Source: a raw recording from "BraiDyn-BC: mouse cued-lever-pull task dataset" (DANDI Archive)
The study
Water-restricted, head-fixed mice learned over 15 sessions to pull a lever with the right forelimb within 1 s of a tone and hold it for a water drop, while the whole dorsal cortex was imaged. The collection was made to relate cortex-wide activity to movement and learning.

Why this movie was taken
It is one of many, not chosen for its content: training day 13, male VGluT1-Cre::Ai162 mouse VG1-GC#61, awake. GCaMP6s in excitatory neurons reports population calcium, not single cells, through intact skull. Left panel: blue-excited fluorescence, fixed contrast. Right panel: blue minus violet dF/F against each pixel's 25th percentile, -5.3% (black) to +30.1% (white); some vessel signal can remain. Olfactory bulbs top, visual cortex bottom, left hemisphere left. 199 frames over 59.4 s, about 0.3 s each (9 raw frames averaged), so faster events are blurred. No spatial scale. Tones: 3.8 and 58.6 s (successful pulls; water 4.3, 59.1 s), 34.3 s (pull too short, no water), 10.4 and 21.9 s (missed). Longer pulls: 4.0-4.6, 34.4-36.0, 45.2-45.7, 53.1-53.6, 58.8-59.4 s, with brief ones between. Licks: 4.0-4.5, 34.5-36.1, 45.2, 53.1-53.3, 58.8-59.4 s. Load-sensor body movement varies throughout.

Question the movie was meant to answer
Does activity across the dorsal cortex change around tones, pulls, licks and other movements, and where and when?

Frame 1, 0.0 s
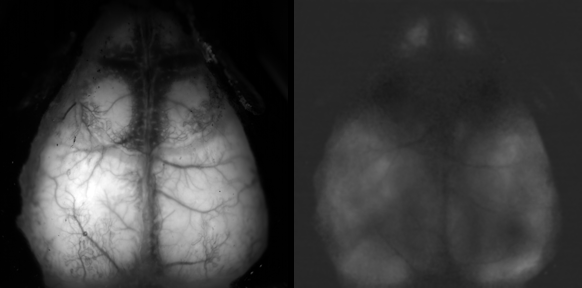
The excitatory neurons of the dorsal cortex are active but unevenly so in this awake mouse, nearly 4 s before the first tone. GCaMP6s population calcium is modestly above each region's own low reference in lateral, probably somatosensory, cortex of both hemispheres, with small stronger patches. It is also raised in posterior, probably visual, cortex and in the paired olfactory bulbs. Frontal motor areas sit at or slightly below reference, so no strong motor-cortical activation is visible yet. The raised sensory areas may reflect whisking, sniffing or posture, or spontaneous activity; this frame cannot separate them.

The system is a sheet of glutamatergic neurons linked by thalamic input, long-range cortical axons and the callosum, which helps couple the hemispheres. Firing opens calcium channels, and GCaMP6s reports the calcium rise, outlasting the spikes by hundreds of milliseconds. Brightness in the raw fluorescence panel mostly follows expression, illumination and overlying vessels, so the dF/F map is the better guide to activity.

The mouse has learned to turn a tone into a right-forelimb pull for water. Left motor and forelimb somatosensory cortex chiefly serve that limb, while licking and body movement engage both hemispheres. The recording tests whether tones, pulls, licks and movement bring local or cortex-wide changes.

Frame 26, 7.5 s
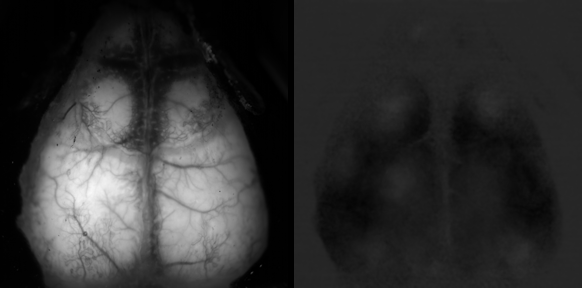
The cortex passes through a bilateral burst of excitatory activity around the rewarded pull, then falls quiet within about two seconds. Before it, limb/trunk somatosensory cortex and the olfactory bulbs peak together by 0.6-1.5 s while the load sensor registers body movement, and visual cortex flares on the right at 1.8 s, then the left at 2.7 s. Lateral (probably whisker and face) and frontolateral cortex climb on both sides from 2.7 s although the load sensor is nearly still, so face movement, arousal or anticipation may have begun before the tone.

Frontolateral activity then roughly doubles by 3.9 s, within 0.4 s of the tone and as the pull starts, so hearing and movement cannot be separated. Limb/trunk cortex follows, rising from about 1-2% to 12-14% dF/F between 3.9 and 5.1 s, equally on both sides; this fits licking and body movement better than a right-forelimb command alone.

By 6.3 s frontal and lateral cortex drop below reference while medial patches linger, more strongly on the left; by 7.5 s these have faded too. Reduced firing probably explains most of this, but leftover blood-volume signal, suggested by the midline sinus shining at 4.2-4.5 s, could deepen the dip.

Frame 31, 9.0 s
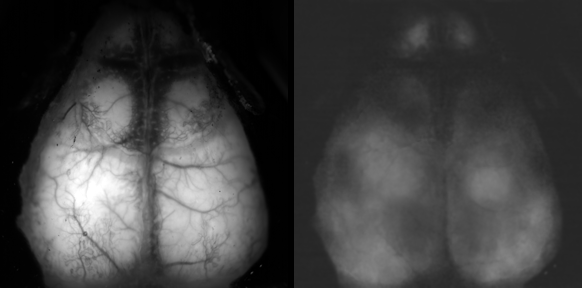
The cortex leaves its quiet state and re-enters a broad, bilateral active state without a tone, water drop, lick or lever pull, so the task cannot be its direct trigger. Calcium stays low until 8.1 s, climbs most steeply between 8.4 and 8.7 s, then slows by 9.0 s, as expected when many neurons start firing together and GCaMP6s integrates their calcium.

The medial patches, probably hindlimb or trunk somatosensory cortex, are among the first to rise, reaching 10-11% dF/F on both sides. The right stays compact, while the left spreads forward and laterally, perhaps into forelimb cortex. Posterolateral, probably visual and neighbouring, cortex joins on both sides, but frontal motor cortex stays near reference. The load sensor records strong body movement in this period (1.6 times average for 8-10 s), so sensory feedback from a posture shift or stepping is the likely drive, with arousal perhaps recruiting visual areas.

The olfactory bulbs dip before rising alongside the cortex, so here they are not independent of it; sniffing that accompanies movement or arousal could link them.

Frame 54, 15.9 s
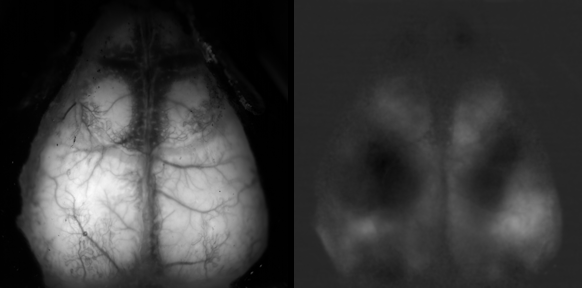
The cortex answers, or at least follows, the missed 10.4 s tone with frontolateral activity, then passes through a second, untoned frontolateral burst into a pattern that leaves somatosensory cortex quiet. The movement burst has largely collapsed by 10.2 s, visual cortex last. Frontolateral cortex rises on both sides within 0.4 s of the tone and stays raised for about two seconds while the load sensor is almost still, so hearing, a withheld pull or face movement could drive it, but body movement hardly could. A right visual focus peaks at 11.4 s. Lateral cortex joins by 12.3 s, and limb/trunk cortex rises weakly around a brief, late pull at 12.5 s.

Most areas dim by 13.5 s. At 13.8 s the frontolateral bands leap to about 16% dF/F on the left and 10% on the right as visual cortex sinks, with no tone, pull or lick, so such a burst needs no tone. By 14.7 s activity has moved to medial frontal, midline (probably retrosplenial) and posterolateral (probably higher visual) cortex around quiet limb/trunk and far-posterior visual cortex. The mouse is nearly still then, which fits missing sensory drive. By 15.9 s the right posterolateral patch has expanded well beyond the left.

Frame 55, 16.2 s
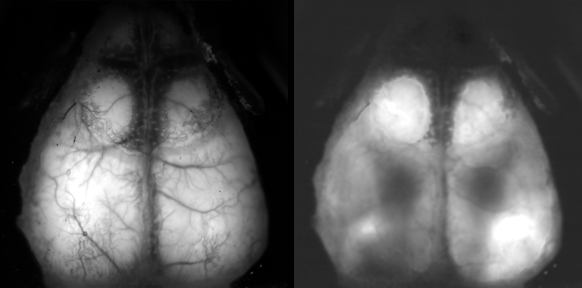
The excitatory network ignites across almost the whole dorsal cortex within 0.3 s, the largest surge so far, and does so on top of the arrangement it had at 15.9 s. Mean cortical dF/F rises by about 12 points: frontal motor cortex on both sides goes from 2% to 21-25%, and right posterolateral and visual cortex reach about 27%, touching the top of the scale. The raw blue fluorescence climbs by most of that amount (16-20% in frontal cortex), off-brain tissue changes by only 1-2%, and the olfactory bulbs do not rise, so this is mainly real calcium rather than an illumination or correction fault.

The surge is uneven. Limb/trunk somatosensory cortex gains least in both hemispheres, leaving paired quiet cores, and left visual cortex reaches only about 7%, so the posterior asymmetry persists. Recurrent and callosal excitation could synchronize such a volley. No tone or lick is listed, and the next brief pull comes 0.5 s later, so movement preparation, an arousal change or a spontaneous event could each underlie it. Cortex-wide flashes of this size occur as epileptiform events in some other GCaMP6 mouse lines (PMC5604087); nothing here tests that, but it cannot be excluded.

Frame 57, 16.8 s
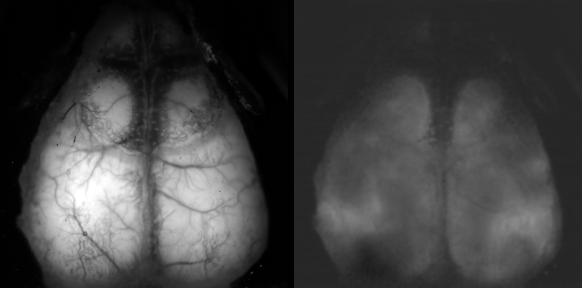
The cortex lets its surge die away within 0.6 s and enters a flatter state with matching lateral bands in the two hemispheres, as the mouse briefly moves the lever. Frontal motor cortex falls from over 20% to about 5% dF/F and right posterolateral cortex by half, in steps through 16.5 s, and the raw blue fluorescence falls with them, so excitatory firing probably stopped abruptly. Inhibition and synaptic fatigue after a synchronous volley are likely causes.

Limb/trunk somatosensory cortex hardly falls and stays at about 7%, so its contrast with neighbouring areas dissolves. Brief pulls at 16.7 and 17.0 s and average body movement in this period make sensory feedback a plausible reason why these neurons alone keep their activity.

By 16.8 s the left lateral band, probably posterior whisker or higher visual cortex, has spread to the hemisphere's edge and nearly matches the right. Visual cortex remains unequal: the left far-posterior part stays near reference while the right is still raised.

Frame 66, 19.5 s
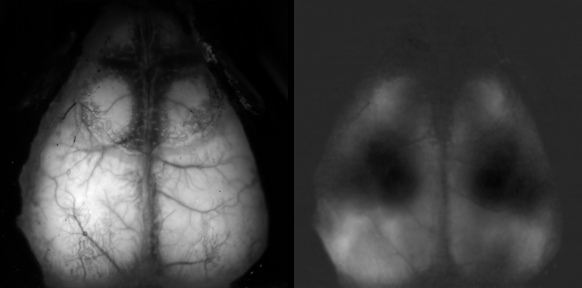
The cortex drops from its movement-related state into a low state, then fires two separate posterior surges while somatosensory cortex stays quiet. At 17.1-17.4 s, just after the brief pulls, limb/trunk cortex is still raised, the left lateral band peaks and the olfactory bulbs rise as frontolateral cortex falls below reference, perhaps with a sniff. By 17.7 s almost the whole cortex is quiet, with only a left lateral remnant.

At 18.3 s visual and neighbouring cortex flares on both sides, to about 15% dF/F on the left and 12% on the right, then collapses within 0.3 s. What remains at 18.6 s is a ring of probable higher visual areas around a quiet core, probably primary visual cortex. By 19.2 s only a midline, probably retrosplenial, and parietal strip stays active, while limb, trunk and whisker somatosensory cortex sink further, probably from reduced sensory and recurrent drive, though blood-volume signal could deepen the dip.

Between 19.2 and 19.5 s posterior cortex, including the left visual core, and paired frontolateral areas rise again. No tone, pull or lick is listed and the load sensor is almost still in this period, so these surges are probably spontaneous changes of network state.

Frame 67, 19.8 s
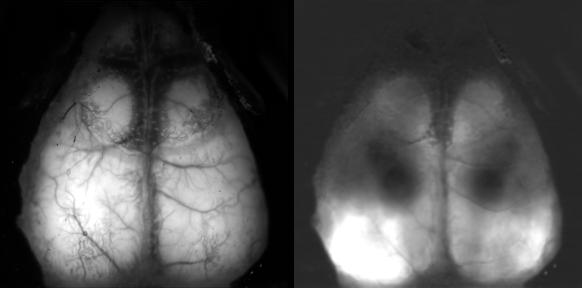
Excitatory neurons in posterior cortex escalate the synchronized rise that began at 19.5 s. Within 0.3 s, left visual and neighbouring lateral cortex climbs to the top of the dF/F scale, so its true peak is hidden. The right counterpart rises strongly too, mostly laterally, while its medial visual part lags. Recurrent excitation and callosal axons probably help spread such a surge; the left bias could come from stronger visual drive through the right eye or from a spontaneous event starting there.

Frontal activity changes from paired frontolateral spots to a broader, more medial motor field, and the midline, probably retrosplenial, strip rises. Limb/trunk somatosensory cortex remains the quietest region, just above reference, but its low zone shrinks to compact cores as lateral, probably whisker, cortex recovers.

The raw blue fluorescence rises by nearly as much as the corrected signal, about 26% in left visual cortex, and off-brain tissue and the olfactory bulbs barely change, so this is mainly calcium. The mouse is nearly still on the load sensor, no pull or lick is listed and the next tone is 2 s away, so neither body movement nor the task is a likely trigger.

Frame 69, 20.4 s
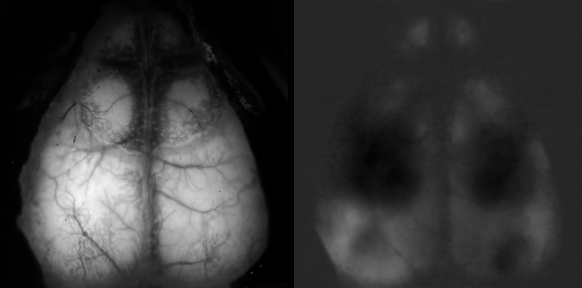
The synchronized posterior surge collapses as quickly as it rose, leaving excitatory cortex in a low state with primary and higher visual areas separated. Left visual calcium halves between 19.8 and 20.1 s. Its core, probably primary visual cortex, falls ahead of the surrounding higher visual areas, repeating the arrangement at 18.6 s; by 20.4 s the right core is near or below reference. A brief volley ended by inhibition and synaptic fatigue could explain this, with the surround still driven.

The quiet limb/trunk somatosensory cores deepen and expand into neighbouring, probably forelimb and whisker, cortex, more widely on the left. Frontal motor activity shrinks to weak patches, stronger on the right.

Meanwhile both olfactory bulbs rise, perhaps with sniffing, so a uniform offset cannot explain the pattern. The raw blue fluorescence rose and falls with the corrected signal, so both the 19.8 s peak and its loss are mainly real calcium. No tone, pull or lick accompanies the change, and the cortex is behaving as a network that can ignite and silence itself within about a second.

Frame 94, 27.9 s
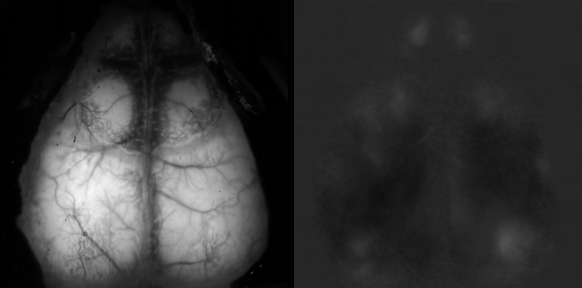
The cortex follows the missed 21.9 s tone with an immediate frontolateral burst, and three seconds later enters a sensorimotor burst when the mouse pulls the lever too late. Most of it is low at 21.6 s, after a right posterolateral patch and the olfactory bulbs have faded. In the 0.3 s that begins with the tone, frontolateral bands, probably anterolateral motor and face cortex, leap from about 1% to 14% dF/F on the left and 9% on the right, while whisker and visual cortex stay depressed. The load sensor is almost still until 24 s, so body movement is an unlikely cause. A rise also followed the earlier missed tone, which strengthens the link, but an equally abrupt one came without a tone at 13.8 s.

By 24.0 s lateral cortex and a right-dominant visual patch have joined. Limb/trunk cortex then rises on both sides to 10-12% by 25.2 s, together with the bulbs and a bright midline sinus, around a pull at 24.9-25.1 s. No lick accompanies it, so pulling and body movement can drive this state without licking. At 26.7 s frontal cortex is below reference and only faint limb/trunk activity remains; by 27.9 s weak frontolateral spots, bulbs and a right visual focus are left.

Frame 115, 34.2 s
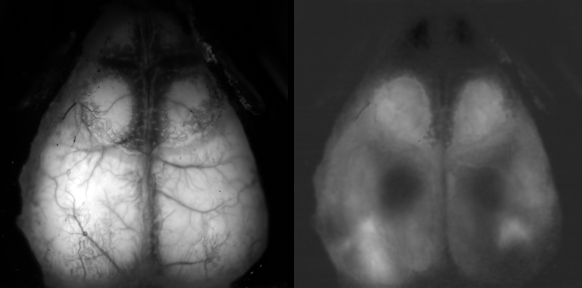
The cortex alternates between two bilateral states and is back in the frontal-posterior one as the 34.3 s tone starts. At 28.8 s, frontal motor, midline (probably retrosplenial) and posterolateral cortex are active around quiet limb/trunk somatosensory cores. Around a brief, lick-free pull at 29.4 s those cores fill in, from about -1% to 9-10% dF/F, the midline sinus shines, posterolateral bands strengthen and the olfactory bulbs rise, while frontolateral cortex falls. Movement feedback is the likely cause, with some blood signal or brain shift added. The bands outlast the rest at 31.2 s.

Frontolateral cortex then leaps by about 9 points within 0.3 s at 31.8 s and plunges below reference by 33.0 s, with no tone, pull or lick. This weakens the link between such bursts and missed tones.

Frontal and left visual cortex climb again from 33.9 s, before the tone, perhaps through anticipation, arousal or spontaneous switching. By 34.2 s frontal and posterior cortex are strongly active, especially left visual cortex at 18%, while limb/trunk cores and bulbs stay low. This frame's averaging includes the tone, so only the earlier part of the rise can be called preparation.

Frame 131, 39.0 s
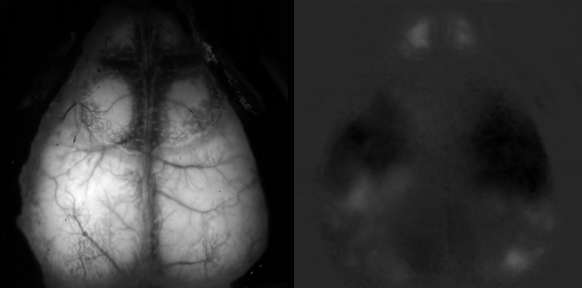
The cortex switches from its frontal-posterior state into bilateral sensorimotor activity during the unrewarded pull and licking. Frontal and frontolateral cortex peak at 34.5-34.8 s, just after the tone and at pull onset. Limb/trunk somatosensory cores fill in by 35.1 s while medial frontal cortex falls and posterior activity narrows to a strong right visual strip. Without water, the resemblance to 5.1 s suggests that movement and its sensory feedback can drive this pattern without reward. The midline sinus shines from 34.5 s and dims when the pull ends at 36.0 s, so it probably reflects blood signal or brain shift.

Limb/trunk activity is strongest at 36.6 s, about 15% dF/F on the left, after release and the last listed lick. GCaMP6s decay alone would not raise it, and the load sensor records its strongest movement of the recording so far in 36-38 s, so continued body movement probably contributes. Activity then fades through 38.1 s. By 39.0 s anterolateral somatosensory cortex is deeply below reference, more widely on the right, consistent with reduced firing, although late blood-volume signal could deepen it. The bulbs, raised since 35.7 s, peak at 38.7 s and outlast the cortical response, perhaps through sniffing.

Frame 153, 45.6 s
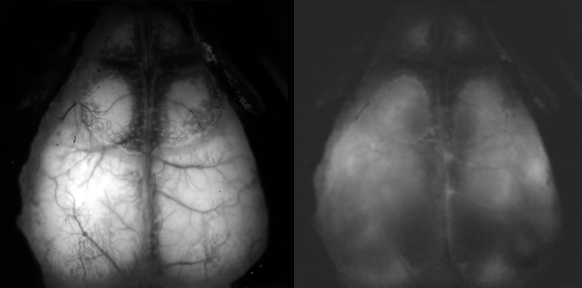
The cortex runs twice through a frontolateral-to-somatosensory sequence, each time around an untoned lever pull. At 40.2 s the depressed anterolateral cortex has rebounded into paired frontolateral and lateral, probably face or whisker, bands, 0.4 s before a brief, lick-free pull at 40.6 s. Limb/trunk somatosensory cortex reaches a modest 4-5% dF/F at 40.8 s and the bulbs follow; by 42.3 s most of this has faded and the load sensor is quiet.

Lateral cortex climbs again, first on the right, and the paired bands are strongest near 44.1-44.4 s, before a brief pull at 44.7 s and the longer pull with a lick at 45.2 s. Rising before both movements fits preparation, though face movement is unmeasured. Limb/trunk cortex stays near reference until the pulls, then goes from about 0% to 10-11% by 45.6 s, when calcium is high across lateral frontal and somatosensory cortex on both sides and medial frontal and medial posterior cortex lag.

With neither tone nor water, this strengthens the case that movement and its sensory feedback drive the broad pattern. The bilateral spread exceeds a right-forelimb command. The sinus and vessels brighten at pull onset, so blood signal or brain shift may inflate it.

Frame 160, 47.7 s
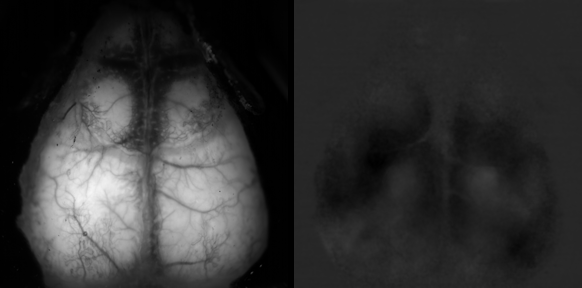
The cortex ends its pull-related burst from front to back, with limb/trunk somatosensory cortex active longest. Just after the pull, at 45.9-46.2 s, calcium stays high across frontal and somatosensory cortex while visual cortex fills in, more on the left, and the olfactory bulbs brighten, perhaps through sniffing. The midline sinus has already dimmed by 45.9 s, so blood signal or brain shift explains less of the broad cortical rise than the last note feared.

Frontal cortex collapses between 46.2 and 46.8 s, while posterior cortex holds until about 47.1 s. By 47.7 s anterior somatosensory, probably forelimb and face, cortex is well below reference, deepest on the left, and the bulbs have faded. The rounded medial patches persist, now stronger on the right, unlike after the first pull. Continued posture adjustment could sustain them. Inhibition and loss of movement drive probably quiet the rest, although delayed blood-volume signal could deepen the dip. Similar dips at 6.3 and 39.0 s suggest a recurring aftermath that does not require reward.

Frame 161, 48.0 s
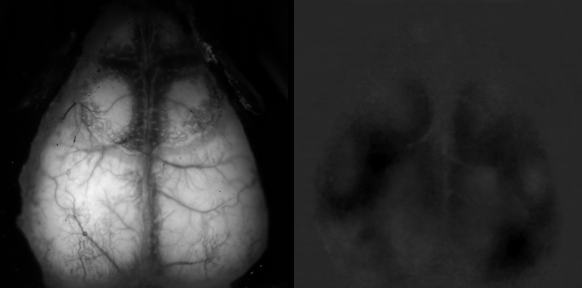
The limb/trunk somatosensory neurons now fall nearly silent too, ending the last cortical activity left from the pull. The left medial patch has almost merged with its surroundings and the right one keeps only a weak remnant near reference, so the drive that outlasted the pull, perhaps posture feedback, has probably stopped. Losing most of the right-hand signal in 0.3 s is quick for GCaMP6s, so a growing blood-volume dip may add to the fall.

The quiet state is not uniform. Left anterior somatosensory cortex stays deeply low, and a right far-posterior focus, probably primary visual cortex, sinks further and widens, while the left counterpart shows only a small, shallow dip. This one-sided loss argues against a global offset.

Meanwhile far-lateral cortex, probably whisker or secondary somatosensory, brightens to about reference in a right-hand patch, with a fainter match on the left. This could begin a rebound like that at 40.2 s, but one small step cannot show it. The olfactory bulbs stay quiet.

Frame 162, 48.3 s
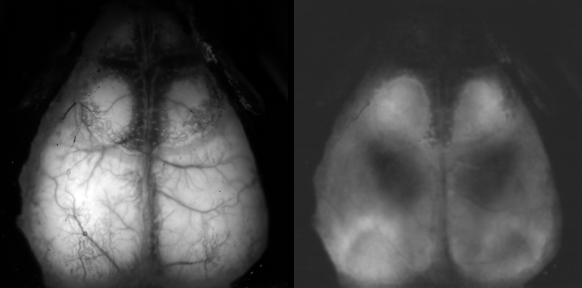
The excitatory cortex jumps from its quiet aftermath into the frontal-posterior state within 0.3 s. Both frontal motor fields rise strongly, to about 13-14% dF/F, and left visual cortex rises most, to about 17%, with an arc of probable higher visual areas brighter than its primary core. Limb/trunk somatosensory cortex on both sides climbs only about 3% above reference, leaving paired quiet cores. The right probable primary visual focus, already the deepest dip there, rises but still lags behind its rim, so the earlier asymmetry persists beneath the lift.

Recurrent and callosal excitation could synchronize such a switch. No tone or lick is listed, but a brief pull follows at 48.7 s, so movement preparation is as plausible as a spontaneous change of state. The far-lateral patch did not lead into paired frontolateral bands of the kind seen at 40.2 s.

The raw blue fluorescence rises by most of the corrected amount, the midline sinus stays darker than the cortex beside it and the olfactory bulbs stay low, so the lift is mainly real calcium. Fine vessels stand out dark because they carry no indicator.

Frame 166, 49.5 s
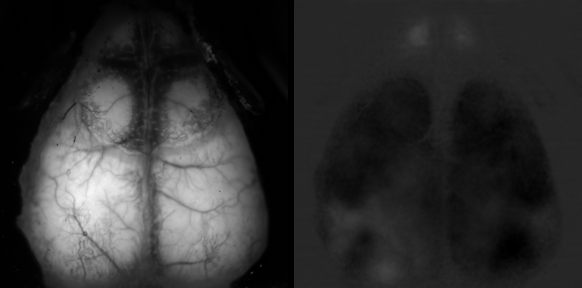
The cortex's frontal-posterior state holds for about half a second, then excitatory activity collapses on both sides while the olfactory bulbs switch on. At 48.6 s frontal motor and left visual cortex are still near their peak, while limb/trunk somatosensory cortex begins to fill in, around a brief, lick-free pull at 48.7 s; sensory feedback from it is a likely reason. The midline sinus brightens in the same view, so some brain shift or blood signal accompanies the movement. By 48.9 s the quiet cores have dissolved and frontal activity has halved, with paired dips emerging in lateral, probably whisker, cortex. By 49.5 s frontal and lateral cortex lie well below reference, with left medial limb/trunk cortex less depressed. This differs from 20.4 s, when those cores deepened and no pull occurred.

Loss of recurrent drive and inhibition probably end the volley. The right probable primary visual focus, briefly lifted with the rest, sinks first and becomes the deepest dip, while weak activity survives in left posterolateral and left far-posterior cortex.

The bulbs rise from 48.6 s and outlast the cortical fall, arguing against a global offset. Sniffing that accompanies the movement is a plausible guess.

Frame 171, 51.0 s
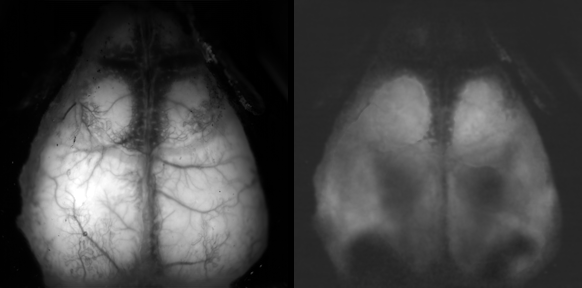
The excitatory cortex sinks to a deep low, makes a weak false start, then builds a new bilateral frontal-lateral state that leaves primary visual cortex out. At 49.8 s frontal and lateral cortex bottom out as the olfactory bulbs fade. By 50.1 s weak paired frontolateral bands and left medial, probably higher, visual cortex rise, the latter to about 10% dF/F while its right counterpart stays at -5%, but these partly fall back by 50.4 s. Frontal motor and lateral, probably whisker or auditory, cortex then climb in two steps through 51.0 s around quiet limb/trunk somatosensory cores, with medial frontal cortex reaching 14-16%.

Both probable primary visual areas now stay low, the left more widely, so the left visual lead of 48.3 s is not a fixed part of the frontal state. Frontal and visual populations can evidently be recruited separately, perhaps by different thalamic or arousal inputs. No tone, lick or pull of any length is listed, and the load sensor is quiet, so whisking or spontaneous switching is a guess. The raw blue fluorescence rises by about three quarters of the corrected amount in frontal cortex and the sinus does not shine, so most of the lift is calcium.

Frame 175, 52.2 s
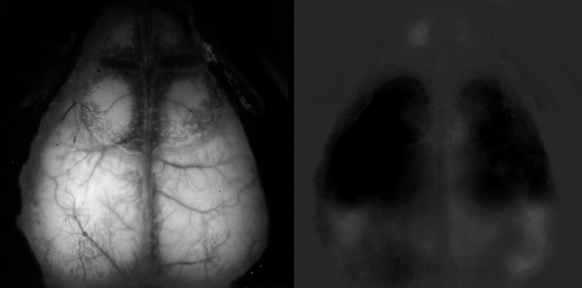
The excitatory cortex shuts down from its lateral frontal and somatosensory areas inward, reaching one of the deepest lows in these views about a second before the 53.1 s pull. By 51.3 s anterolateral cortex loses activity, first and most widely on the left. Medial frontal, probably secondary motor or cingulate, cortex holds out longest, more strongly on the right, until 51.9 s. By 52.2 s frontal and limb/whisker somatosensory cortex are far below reference; the left reaches the scale floor, hiding its true minimum.

Posterior cortex escapes this silence: paired posterolateral, probably higher visual or auditory, patches fade but remain raised, while the right probable primary visual dip fills toward reference. Withdrawal of recurrent and thalamic drive probably spares these areas, though blood-volume signal may exaggerate the frontal depth.

The olfactory bulbs rise from 51.3 s and fade by 52.2 s, the right more completely. They rise here without limb/trunk activity, a pull or much body movement, as at 20.4 s, so movement is not their only drive; sniffing or arousal is a guess. No tone or lick is listed.

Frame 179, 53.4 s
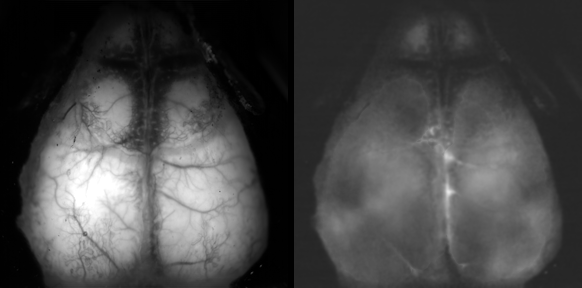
The excitatory cortex climbs out of its silence into the broad sensorimotor state as the mouse pulls and licks without a tone. Limb/whisker somatosensory cortex stays deeply low at 52.5 s, while the posterior patches weaken. By 52.8 s medial limb/trunk cortex has returned to about reference, leaving anterolateral and whisker areas low. Calcium then rises on both sides through 53.1 and 53.4 s, strongest in limb/trunk somatosensory cortex, which gains about 17 points in 0.9 s, especially the right, and in posterolateral cortex. Left medial frontal and lateral whisker cortex lag.

No paired frontolateral bands come first, unlike before the 45.2 s pull, so they are not a required preparatory step. Recovery starting slightly before the listed pull could reflect postural movement or waning inhibition, since no earlier brief pull is listed; sensory feedback probably adds to the later rise. Left somatosensory blue fluorescence also brightens, supporting real calcium, although the shining sinus suggests blood signal or brain shift inflates it.

The bulbs now rise with the cortex, so their pairing with cortical collapse is not fixed.

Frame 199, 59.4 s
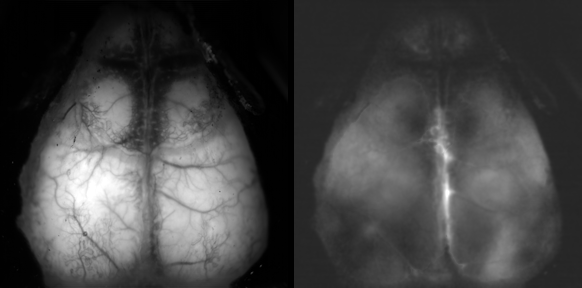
The excitatory cortex completes another pull aftermath, then cycles from frontolateral to sensorimotor activity around the final rewarded tone. From 53.7 to 54.9 s, after the 53.1-53.6 s pull, limb/trunk somatosensory cortex holds at about 14% dF/F with raised posterolateral bands, while frontal motor cortex falls to reference or below. The load sensor records strong movement in 54-56 s, so continued body movement probably sustains this. The sinus dims only partly and brightens again at 54.9 s, so blood signal or brain shift may contribute. By 56.4 s, as the mouse becomes still, most activity is gone except a left posterolateral band and the olfactory bulbs, with visual dips beside them.

Frontolateral cortex rises from 56.7 s, peaks at 58.2 s around quiet limb/trunk cores and is already falling as the 58.6 s tone sounds; the tone adds no step. Frontal cortex was also raised before the other two tones followed by pulls, but not before both misses; five trials only hint at readiness.

By 59.4 s, with pull, licks and water, limb/trunk cortex fills in, lateral (probably face) cortex stays active and medial frontal cortex drops. The similarity to unrewarded 35.1 s again favours movement and sensory feedback over reward, though the very bright sinus may inflate it.

